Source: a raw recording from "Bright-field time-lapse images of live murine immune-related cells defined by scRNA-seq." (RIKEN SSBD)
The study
The depositors filmed single live mouse cells in bright field, then isolated each with an automated cell picker and assigned its type by single-cell RNA sequencing. One set covers three cell lines (T cell, leukemia, hematopoietic progenitor); the other covers primary peripheral blood mononuclear cells (CD4+ T, CD8+ T and B cells).

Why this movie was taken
It is one of many recordings pairing a cell's label-free appearance over time with its sequenced type. This cell was typed as a primary blood CD4+ T cell. Greyscale transmitted light, Nikon Ti2-E inverted microscope, 20x objective, one focal plane; there is no fluorescent marker, and brightness is optical contrast that depends on focus. 30 frames, 1 min apart, 0 to 29 min. The field is a 32 x 32 µm crop, enlarged 4x (bicubic) to 0.08 µm per pixel from 0.32, so fine detail is limited. Contrast is fixed; no frames were dropped or averaged. The crop appears to be re-centred on the cell in each frame (inferred), so travel across the dish cannot be read. No treatment, stimulus or control is recorded; medium, temperature and substrate are unknown. The movie was not chosen for any event.

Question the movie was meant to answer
What do this cell's outline, size and internal texture look like over 29 min, and do they change?

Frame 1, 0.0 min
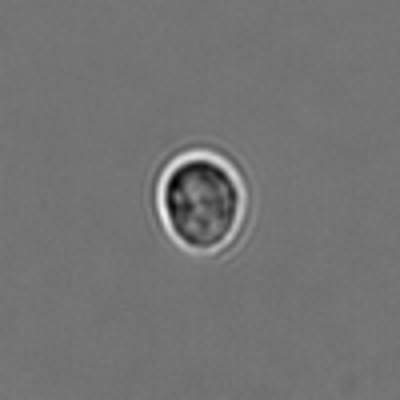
This primary mouse CD4+ T cell appears to be in a compact, quiescent-looking state, with a smooth, closed outline and no lamellipodium, uropod or bleb. It measures roughly 6 by 7.5 µm, depending on where in the bright rim the edge is drawn, which suits a small resting lymphocyte rather than an enlarged, activated blast.

In such cells a nucleus packed with condensed chromatin fills most of the volume, leaving a thin shell of cytoplasm with a few mitochondria. The mottled interior here therefore probably comes mostly from chromatin clumps, with organelles contributing near the edge, though unlabelled contrast cannot separate them. Beneath the membrane, cortical actin and myosin, linked to it by ERM proteins, hold circulating T cells round. Chemokine or antigen-receptor signals, or adhesion, can break that symmetry within minutes and polarise the cell.

This cell is already slightly oval, tapering toward one end, with a faint corner on one flank. That could be mild cortical polarity, a deformable nucleus, or simply its resting orientation, and one frame cannot decide. With no recorded stimulus, the movie tests whether the cortex and interior stay steady or remodel spontaneously over 29 min; migration cannot be judged because the crop apparently follows the cell.

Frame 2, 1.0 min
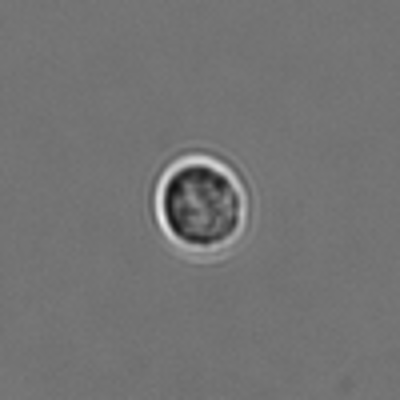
The T cell loses about half of its elongation within a minute: its dark body goes from about 5.6 by 6.9 µm to about 5.8 by 6.5 µm, and its long axis swings by roughly 25 to 40°. The tapered end draws in while the sides widen, so the projected area hardly changes, giving no sign of swelling or shrinkage. One flank flattens slightly between rounded shoulders, and some of the mottling inside is rearranged, with a dark patch now under that flank.

One explanation is that cortical actomyosin tension has shifted, pulling in the tapered end and deforming the nucleus and cytoplasm beneath. The other is that a loosely attached ovoid cell has rolled, showing a different profile and a different slice of chromatin and organelles. One focal plane cannot separate these, but either way the earlier taper was not a stable polarity axis.

A pale crescent outside the formerly tapered end is broader than the faint arc there before. It could be a thin membrane protrusion or just a diffraction fringe; persistence or growth would favour a protrusion.

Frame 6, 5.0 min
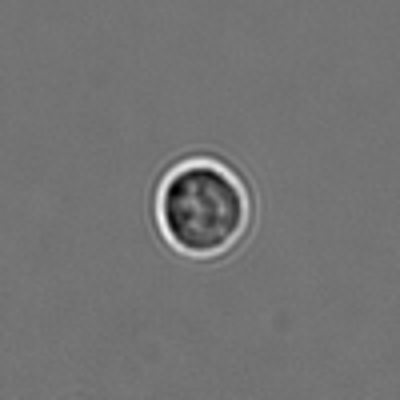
The T cell keeps changing shape slightly without settling on a front or rear. Its pale crescent persists at 2 min but has gone by 3 min, when the rim there becomes broader and brighter. It never grew outward, so it was either a thin membrane fold that lasted a minute or two and was withdrawn, or a fringe from a tilted cell; the loss fits both.

At 3 min a blunt corner marks the opposite flank from the one flattened earlier. By 4 min the cell has narrowed to about 5.6 by 6.3 µm, and at 5 min it is rounder again, with the original flank flattened once more. Such reversals suit a soft cortex whose actomyosin tension fluctuates, though rocking of a loosely attached cell could add to them.

The cell hardly moves relative to a faint background speck at first, then shifts about 3.4 µm between 2 and 3 min and 2.7 µm between 4 and 5 min. Over the first of these steps the broad interior pattern survives, turned by only about 13°, whereas slip-free rolling that far, about 60°, should have replaced it. The cell therefore probably slid or drifted. Much of the mottling rearranges in the later minutes, although a dark spot just off centre recurs; it could be a clump of heterochromatin.

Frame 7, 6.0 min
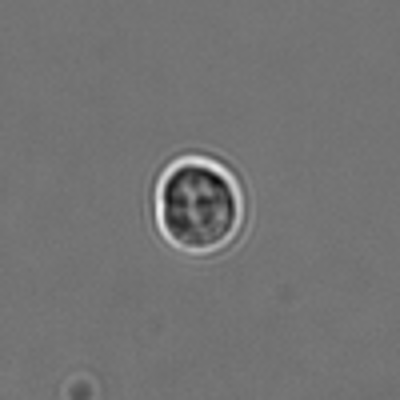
The T cell narrows again, its dark body going from about 6.0 by 6.5 µm to 5.6 by 6.4 µm, close to its 4 min size. It is therefore still fluctuating rather than elongating steadily, and the small drop in area is within edge uncertainty. One flank straightens and may dent slightly while the opposite shoulder slopes, without any protrusion. Uneven cortical tension or a slight tilt could each do this.

Inside, two dark patches now sit side by side across a pale strip. They have about the same spacing as a fainter pair at 5 min but lie about 1 µm away; if they are the same chromatin clumps, the nucleus has probably shifted or turned modestly. The darkest zone under the rim has also moved to another shoulder, which slightly favours turning, though a focus change could contribute.

Faint background specks shift together by roughly 2 µm relative to the cell, which could be passive drift and is not evidence of crawling.

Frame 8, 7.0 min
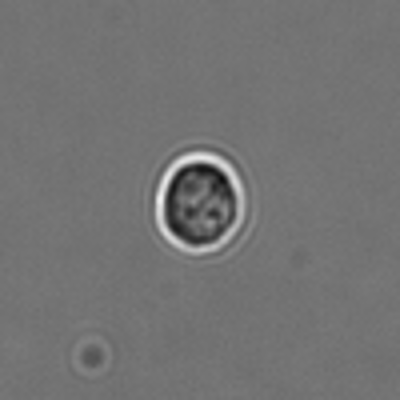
The T cell rounds out its sloping shoulder and loses the slight dent in the opposite flank, while one side near its narrower end becomes a little flatter. Its dark body stays about 5.6 µm wide and is about 6.6 µm long, against 6.4 µm before, so neither growth nor sustained elongation is evident. The short-lived dent and slope favour small, reversible changes in cortical tension or a slight tilt over a stable front and rear.

Inside, a pair of dark patches about 1.8 µm apart now lies roughly 1.4 µm from where a similar pair sat at 6 min. If these are the same chromatin clumps, their joint shift with little turning in the image plane suggests that the nucleus moved within the cell or the whole cell rolled slightly. The dark margin is also more even, which a focus change could produce, so their identity remains uncertain.

The background specks shift together again, by about 3 µm relative to the cell. With no visible protrusion, passive displacement is likelier than crawling.

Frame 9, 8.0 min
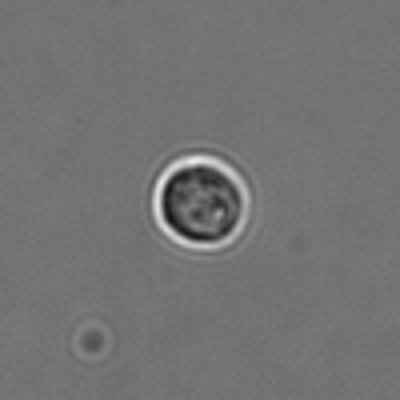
The T cell appears to turn as a unit this minute, while also rounding slightly. Four dark patches inside, including the pair from 7 min, still about 1.9 µm apart, all swing the same way around the cell centre by roughly 20 to 40 degrees. The outline's long axis tilts in the same sense, and the dark body goes from about 5.6 by 6.6 µm to about 5.8 by 6.4 µm with little change in area. Mottling and outline turning together suggest a nucleus carried round by a loosely held cell more than cortical contraction alone, though a nucleus rotating within a remodelling cell remains possible.

A small bright spot now stands out beside one of the paired dark patches, where the interior was already pale. It could be a refractile vesicle or lipid droplet, or a gap between chromatin clumps brought into focus. The cell still has no protrusion, and background specks again shift together relative to it by about 1.3 µm, so passive turning and drift are likelier than crawling.

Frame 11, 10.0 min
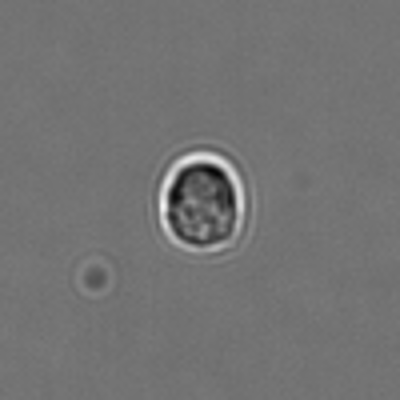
The T cell first rounds up, then becomes distinctly oval, so it still holds no lasting axis. Its dark body is about 6 µm across at 9 min but 5.4 by 6.6 µm at 10 min, with almost unchanged area. A rigid prolate cell 5.4 µm wide should not look 6 µm round from its end, so real deformation by uneven cortical tension gains some support, though edge uncertainty and a triaxial cell keep rolling possible.

The interior now looks divided: coarse, pale mottling fills the broader half, while the narrower half is smoother under a dark margin. A nucleus displaced from the organelles could do this, as could tilt. The bright spot blurs at 9 min and may be among the pale patches near the broad end.

The cell shifts about 1 µm, then 4 µm, relative to the specks, the larger move running along its new long axis, broad end first. Crawling is therefore less easily dismissed, but without a visible lamellipodium drift remains possible.

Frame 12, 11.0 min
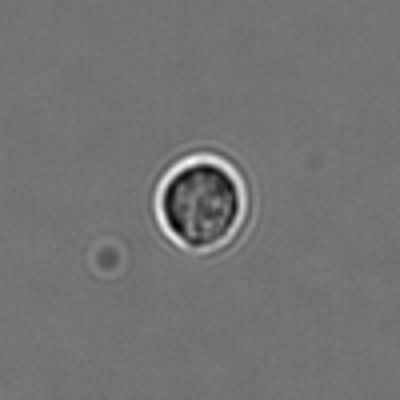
The T cell gives up its elongated shape by widening: its dark body goes from about 5.4 by 6.6 µm to 5.9 by 6.5 µm. The small rise in apparent area is within edge and focus uncertainty. The formerly broad end now narrows to a blunt corner beside a straightened flank, so the 10 min polarity was transient. Cortical tension may have redistributed, or the cell may have rolled.

Inside, the division into smooth and mottled halves has gone; mottling now spans most of the cell within a darker margin. That argues against a lasting displacement of nucleus from organelles. A bright spot again sits beside a dark patch, as at 8 min, but its identity is uncertain after so much rearrangement.

The cell moves about 2 µm relative to the specks, roughly continuing its last direction, but its leading side is now the narrower, flattened one. Without a stable front or visible protrusion, passive drift regains favour over crawling.

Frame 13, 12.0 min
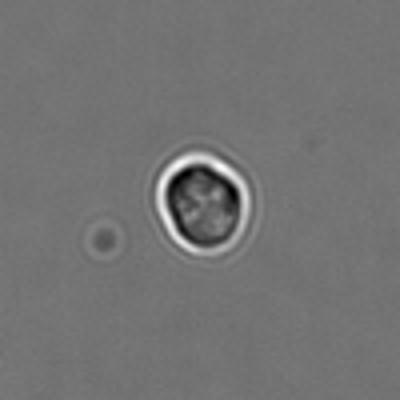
The T cell now draws in one flank on the side roughly opposite the straight edge seen at 11 min, leaving it almost straight between two shoulders. The blunt corner at its other end rounds out, and the body narrows from about 5.9 to 5.7 µm while staying about 6.7 µm long, so no clear volume change is evident. Locally raised cortical actomyosin tension could pull a flank inward, perhaps moulding the nucleus beneath. Any hollow there is under 0.1 µm deep, finer than this image resolves, so a flat-sided cell that simply rolled into profile could look the same.

Inside, a bright spot lies about 0.7 µm from its 11 min position, whereas a dark patch across the cell has a similar location in both frames. If these are the same structures, the interior deformed rather than turning rigidly, although identities remain uncertain.

The cell shifts about 1.6 µm relative to the specks, toward the end that has just rounded. Without a lamellipodium or uropod, drift still explains this at least as well as crawling.

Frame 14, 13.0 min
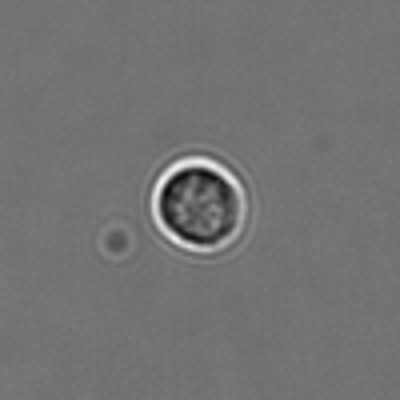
The T cell shortens from its 12 min oval and partly relaxes its flattened flank, so that elongation was another short-lived deformation. Its body is now about 5.8 by 6.4 µm, against 5.7 by 6.7 µm, and the long axis has swung by about 20°. Area changes little, suggesting redistribution rather than swelling.

Beside the flattened flank, one side has lost its dark margin: a smooth pale strip, about 0.8 µm wide and 3 µm long, separates the mottled interior from a dimmer rim. Cytoplasm may have collected there beside an off-centre nucleus, perhaps bulging slightly where the cortex is weaker; tilt or local focus could also produce it. It barely projects, so it is not yet a clear bleb or lamellipodium.

The mottling now appears as finer, more numerous patches, and the earlier bright spot cannot be traced with confidence; chromatin and organelles may have rolled into a different focal slice.

The cell shifts about 1.3 µm relative to the specks, away from the pale side, so that side is not acting as a leading edge, and drift remains sufficient.

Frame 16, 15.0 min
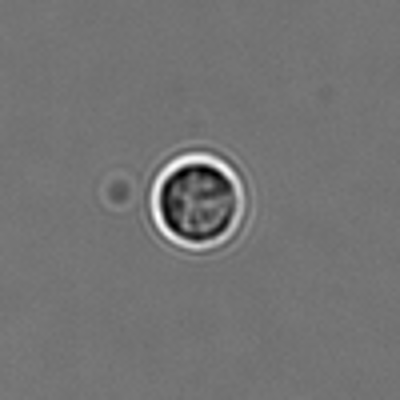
The T cell settles into a nearly circular profile and holds it, with its dark body about 6.1 to 6.2 µm across at 14 and 15 min. This suits a relaxed, evenly tensioned cortex, with no sign of swelling or polarisation. The pale strip closes by 14 min as a dark margin returns all round, so it was not a growing bleb or lamellipodium.

At 15 min a narrower pale band runs inward from the rim on about the same side, beneath a dark bar reaching the centre. These could be a nuclear fold or cleft, cytoplasm between chromatin masses, or a new focal slice.

The cell shifts only about 0.6 µm relative to the specks by 14 min, then about 3 µm. Without slipping, a cell this size would roll roughly 50 to 60° over the larger distance, enough to replace much of the texture. But the texture also changed during the small shift, so spinning in place, internal movement or focus probably contributes. The travel runs across the pale side rather than toward it, and the cell stays round, which favours passive motion over crawling.

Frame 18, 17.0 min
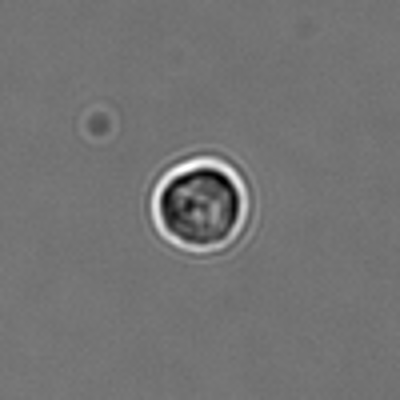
The T cell stays round at 16 min, then flattens one flank by 17 min, with weaker straight stretches elsewhere giving a faintly polygonal outline. Its dark body remains about 6.0 to 6.2 µm across, so nothing suggests swelling or a net loss of volume.

This deformation looks more like a local change in cortical tension than a roll. Between 16 and 17 min, a dark spot off centre and a pale strip across from it keep nearly the same places relative to the cell centre. If these are the same structures, perhaps a chromatin clump and a gap beside it, the outline changed around a mostly unrotated interior. The pale band and dark bar of 15 min are gone, so they were not a stable nuclear fold in view.

The cell shifts nearly 5 µm relative to the specks by 16 min while round, then only about 1 µm while deforming. Its fastest travel thus lacks a visible front, again favouring drift or rolling. The flattened flank lies on the trailing side, but without a uropod this is weak evidence of polarity.

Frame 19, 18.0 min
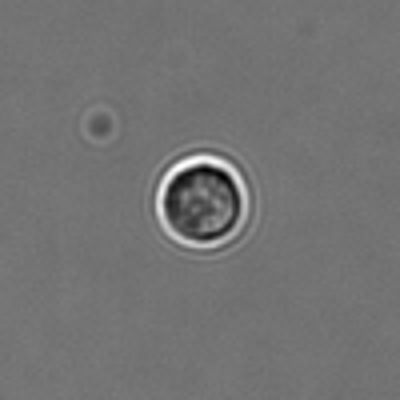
The T cell relaxes most of the flattening seen at 17 min and returns to a nearly round outline, leaving only a faint blunt corner where that flank meets its neighbour. The dark body is about 6.0 µm across, against 6.1 to 6.2 µm before, a difference within edge uncertainty. The flattening was therefore another brief dip in the cortex, probably reversed as actomyosin tension evened out.

The interior rearranges more than the outline. The off-centre dark spot and pale strip of 17 min are gone; a small pale patch ringed by darker material now lies near the centre, with a broad dark zone under one flank and paler mottling opposite. The cell moved only about 0.4 µm relative to the specks, enough for roughly 8° of slip-free rolling, so travel alone cannot explain this. Spinning in place, or chromatin and organelles shifting inside, is likelier. The largest speck looks nearly unchanged, arguing against a large stage-focus shift, although the cell could have bobbed vertically.

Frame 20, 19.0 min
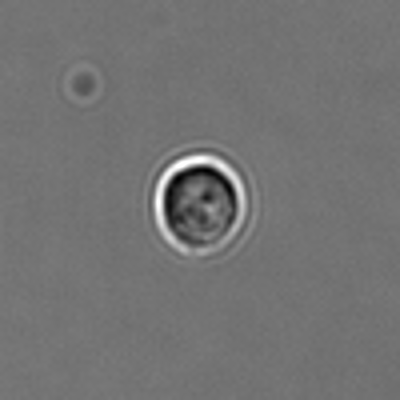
The T cell stretches back into a mild oval, its dark body going from about 6.0 µm across to roughly 5.7 by 6.5 µm with little change in area. The faint corner from 18 min softens, while the opposite end extends and narrows slightly. There the rim dims and the dark margin thins, as if the edge had become shallower. Cytoplasm may be pushing out where the cortex has slackened, but a tilted cell would look similar, and nothing projects as a distinct bleb or lamellipodium.

The cell also shifts about 3.6 µm relative to the largest speck, roughly along its new long axis and toward that extended end. This recalls 10 min and keeps weak motility possible, though the similarly large shift at 16 min occurred while the cell was round, so drift still suffices.

Inside, a compact dark spot beside a pale patch replaces the central ringed patch. Slip-free rolling of nearly 70° over that distance could expose such a new slice, without any internal rearrangement.

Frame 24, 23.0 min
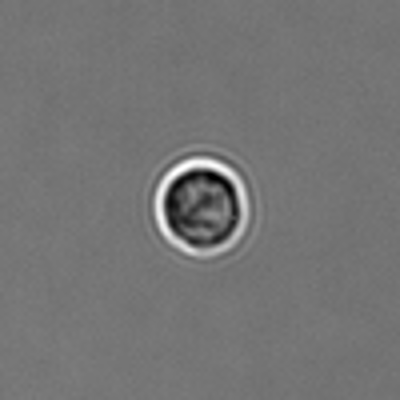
The T cell holds a mild oval longer than before, then abandons it, again failing to set up a stable axis. From 19 to 22 min its dark body stays near 5.8 µm wide and roughly 6.5 to 6.9 µm long. One flank straightens at 20 min, and the end that narrowed at 19 min becomes a blunt point at 22 min. By 23 min the cell is nearly round, about 5.9 by 6.3 µm. Area varies by only about 6%, so cortical tension probably evened out around a constant volume, though tilt could contribute.

Between 20 and 21 min the interior turns as a unit: a pair of dark spots and a pale streak swing together by about 35°, opposite in sense to the turn at 8 min, and the long axis shifts the same way. The cell therefore rocks to and fro rather than spinning steadily. It moves about 2.4 µm relative to the largest speck in that minute; slip-free rolling that far, about 40°, should have replaced this slice, so the cell probably slid or drifted. By 23 min oblique dark bars have replaced the pattern.

With about 4 µm covered the minute before, the cell has kept one general heading for most of the movie so far, whatever its shape. Crawling T cells usually lead with a broad lamellipodium and trail a narrow uropod, so steady drift remains likelier.

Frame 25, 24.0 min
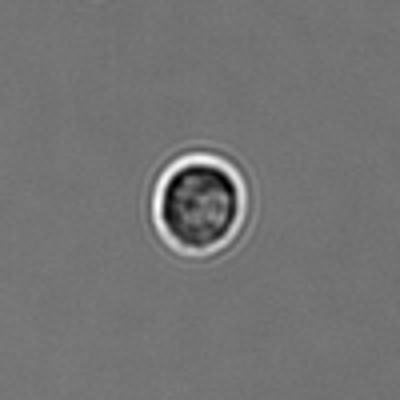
The T cell leaves its round shape again within a minute, lengthening slightly toward one end. Its dark body goes from about 5.9 by 6.3 µm to roughly 5.9 by 6.6 µm with nearly unchanged area, so this is a redistribution of contents rather than growth. A small kink in the flank beside that end at 23 min smooths into a straighter slope, and the end becomes blunt and tapered. Cortical tension may have tightened around the sides and pushed cytoplasm toward it. The dark margin is thinner there, as at 19 min, which could also mean that end is tilted; nothing extends as a bleb or lamellipodium.

The oblique bars inside have gone, replaced by a compact dark spot off centre and paler mottling opposite. They were therefore not a lasting nuclear fold in view. Chromatin may have rolled into another focal slice or shifted with the deformation. With no clear speck left to follow, this interval cannot test for crawling or slip-free rolling.

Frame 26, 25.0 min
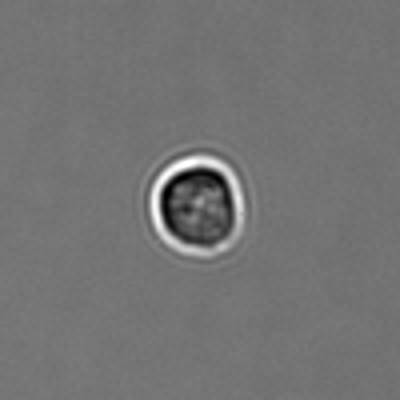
The T cell appears to turn modestly in the image plane while its cortex deforms. The off-centre dark spot and a pale patch nearer the blunt end both swing about 20° the same way around the cell centre, and the tapered end, with its thinner dark margin, moves in that sense too. If these are the same structures, the nucleus was carried round with the cell; a large roll would probably have replaced them. The sense is that of the turn at 8 min and opposite to that at 21 min, which suits a loosely held cell rocking rather than spinning.

Turning alone does not explain the new outline. The smooth oval becomes more angular: two flanks straighten, and a faint notch, too shallow to measure, marks the rim beside the tapered end. Uneven actomyosin tension, or a nucleus pressing against the cortex, could flatten these stretches. The dark body is about 5.8 by 6.5 µm, against 5.9 by 6.6 µm before, so there is no evidence of volume change.

A pale spot brightens near the centre, possibly a gap between chromatin clumps or a vesicle coming into focus. Still no lamellipodium or uropod forms.

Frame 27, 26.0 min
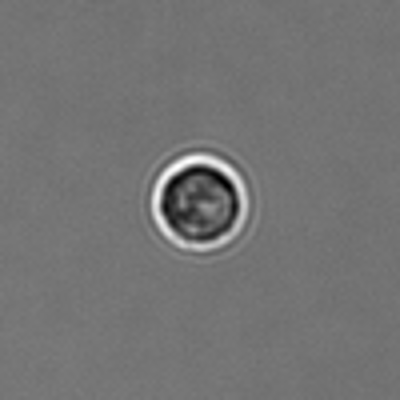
The T cell rounds up again, with its cortex apparently relaxing toward an even tension. The angular flanks and the faint notch beside the tapered end smooth out, leaving only faint facets, and the dark body goes from about 5.8 by 6.5 µm to 6.0 by 6.3 µm. Area falls by only about 3%, within edge uncertainty, so shrinkage is not shown. The dark margin also returns at the formerly tapered end, so that end was neither a lasting front nor a growing protrusion. The cell has come back to a profile about 6 µm across several times, which suggests this is its resting shape, with the ovals and flattened flanks as brief departures.

Inside, larger dark patches and a broader pale area replace the finer mottling. A dark patch about 1.5 µm from the centre could be the 25 min spot moved outward by roughly 0.5 µm, but the surrounding pattern differs too much to be sure. The nucleus may have shifted as the cell recoiled, or a roll may have exposed a new slice.

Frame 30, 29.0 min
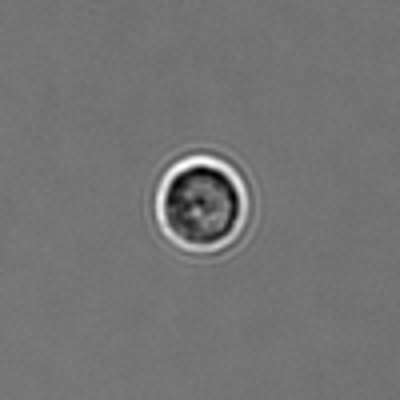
The T cell flattens once more and recovers, ending nearly round and without a stable axis. It is still about 6.0 µm across at 27 min. By 28 min one flank straightens, making the outline angular and about 5.9 by 6.4 µm, and by 29 min that flank has rounded again, leaving a profile of roughly 5.9 by 6.2 µm. Any inward kink is too shallow to resolve. A tiny mark on the rim near that flank at 27 and 28 min was already there at 25 min, before the flattening, and is at the limit of resolution, so it cannot be taken as a membrane fold.

A dark spot near the centre and a dark zone under the flank opposite the flattening recur at 27 and 29 min, turned by about 20°, with a different pattern between. If these are the same structures, the nucleus was displaced and recoiled, or the cell rocked back; continuous one-way rolling is less likely. The bright spot now beside the dark one is new.

Over 29 min the cell shows no clear sustained growth, lamellipodium or uropod. That fits a quiescent cell with a fluctuating cortex, though texture alone cannot establish its activation state.

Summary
This CD4+ T cell behaves like a small, quiescent-looking lymphocyte whose soft surface fluctuates around a round resting shape. In such cells, a cortex of actin and myosin surrounds a chromatin-dense nucleus that fills most of the volume. Here the cell starts oval at 0 min, is rounder by 1 min, then alternates: oval at 10 min, flat-sided at 12, mildly oval at 13, nearly circular at 14 to 16, flattened on one flank at 17, mildly oval at 19 to 22, nearly round at 23, angular at 25, round at 26 to 27, flat-sided at 28 and nearly round at 29. Each departure reverses within minutes, probably through shifting cortical tension, although rocking of a loosely held cell could contribute. Mottling rearranges in most minutes but sometimes turns as a unit (7 to 8, 20 to 21 and 24 to 25 min), not always in the same sense. Relative to background specks the cell travels about 38 µm in 21 min on one general heading whatever its shape, so steady drift explains its travel better than crawling. No lamellipodium, uropod or clear bleb forms, whereas another CD4+ cell in the dataset repeatedly grows protrusions and a tail.

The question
The movie answers this partly. Outline is answered well: the T cell stays closed and smooth-edged, varying between round (9, 14, 18 and 27 min) and mildly oval or flat-sided (0, 10, 12 and 22 min), without a lasting axis. Its dark body spans about 5.4 to 6.9 µm, and projected area stays near 28 to 31 µm², so no sustained growth or shrinkage is resolved; volume is unmeasured because height is unseen. Texture clearly changes, as comparing 8, 13, 23 and 29 min shows, but its cause is mostly unanswered: one focal plane cannot separate chromatin or organelle movement from rolling or a focus change. Activation state is likewise not established.

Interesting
1. Dark and pale patches turn together by about 35° at 7 to 8 min, 35° the other way at 20 to 21 min, and 20° at 24 to 25 min. The whole cell may rock, or its nucleus may rotate inside. By estimate, thermal motion alone could turn a free sphere this size by some 30 to 50° in a minute, so activity is not required. Confidence is high for the first two turns, moderate for the third, low on the cause. Nuclear and membrane labels in fast three-dimensional imaging would distinguish these.

2. The cell becomes oval or flat-sided and recovers within minutes at nearly constant area. This could be active actomyosin fluctuation without polarity. Confidence is moderate that it deforms: it goes from 6 µm round to 5.4 by 6.6 µm between 9 and 10 min, and flattens at 17 min over a little-changed interior. No hollow is resolved, so rolling of an irregular cell is not excluded, and confidence that myosin drives it is low. Fixed cells would show what rolling alone produces; inhibiting myosin or ROCK, or depolymerising actin, would test the mechanism.

3. The cell moves at about 1.8 µm/min net, up to about 5 µm in a minute. The two clearest specks keep their spacing to about 0.1 µm for 11 min, so they do not float independently; they share one frame, on the dish or in the optics. Specks pass two other cells of the dataset in a similar direction, which favours a common drift. Human naive CD4+ T cells given CCL21 polarise and crawl on ICAM-1 at about 14 µm/min or swim at about 6, while unresponsive ones only diffuse (PMC10562802). Confidence in crawling is low. Surface-fixed fiducials, dead-cell controls and ICAM-1 with CCL21 would test it.

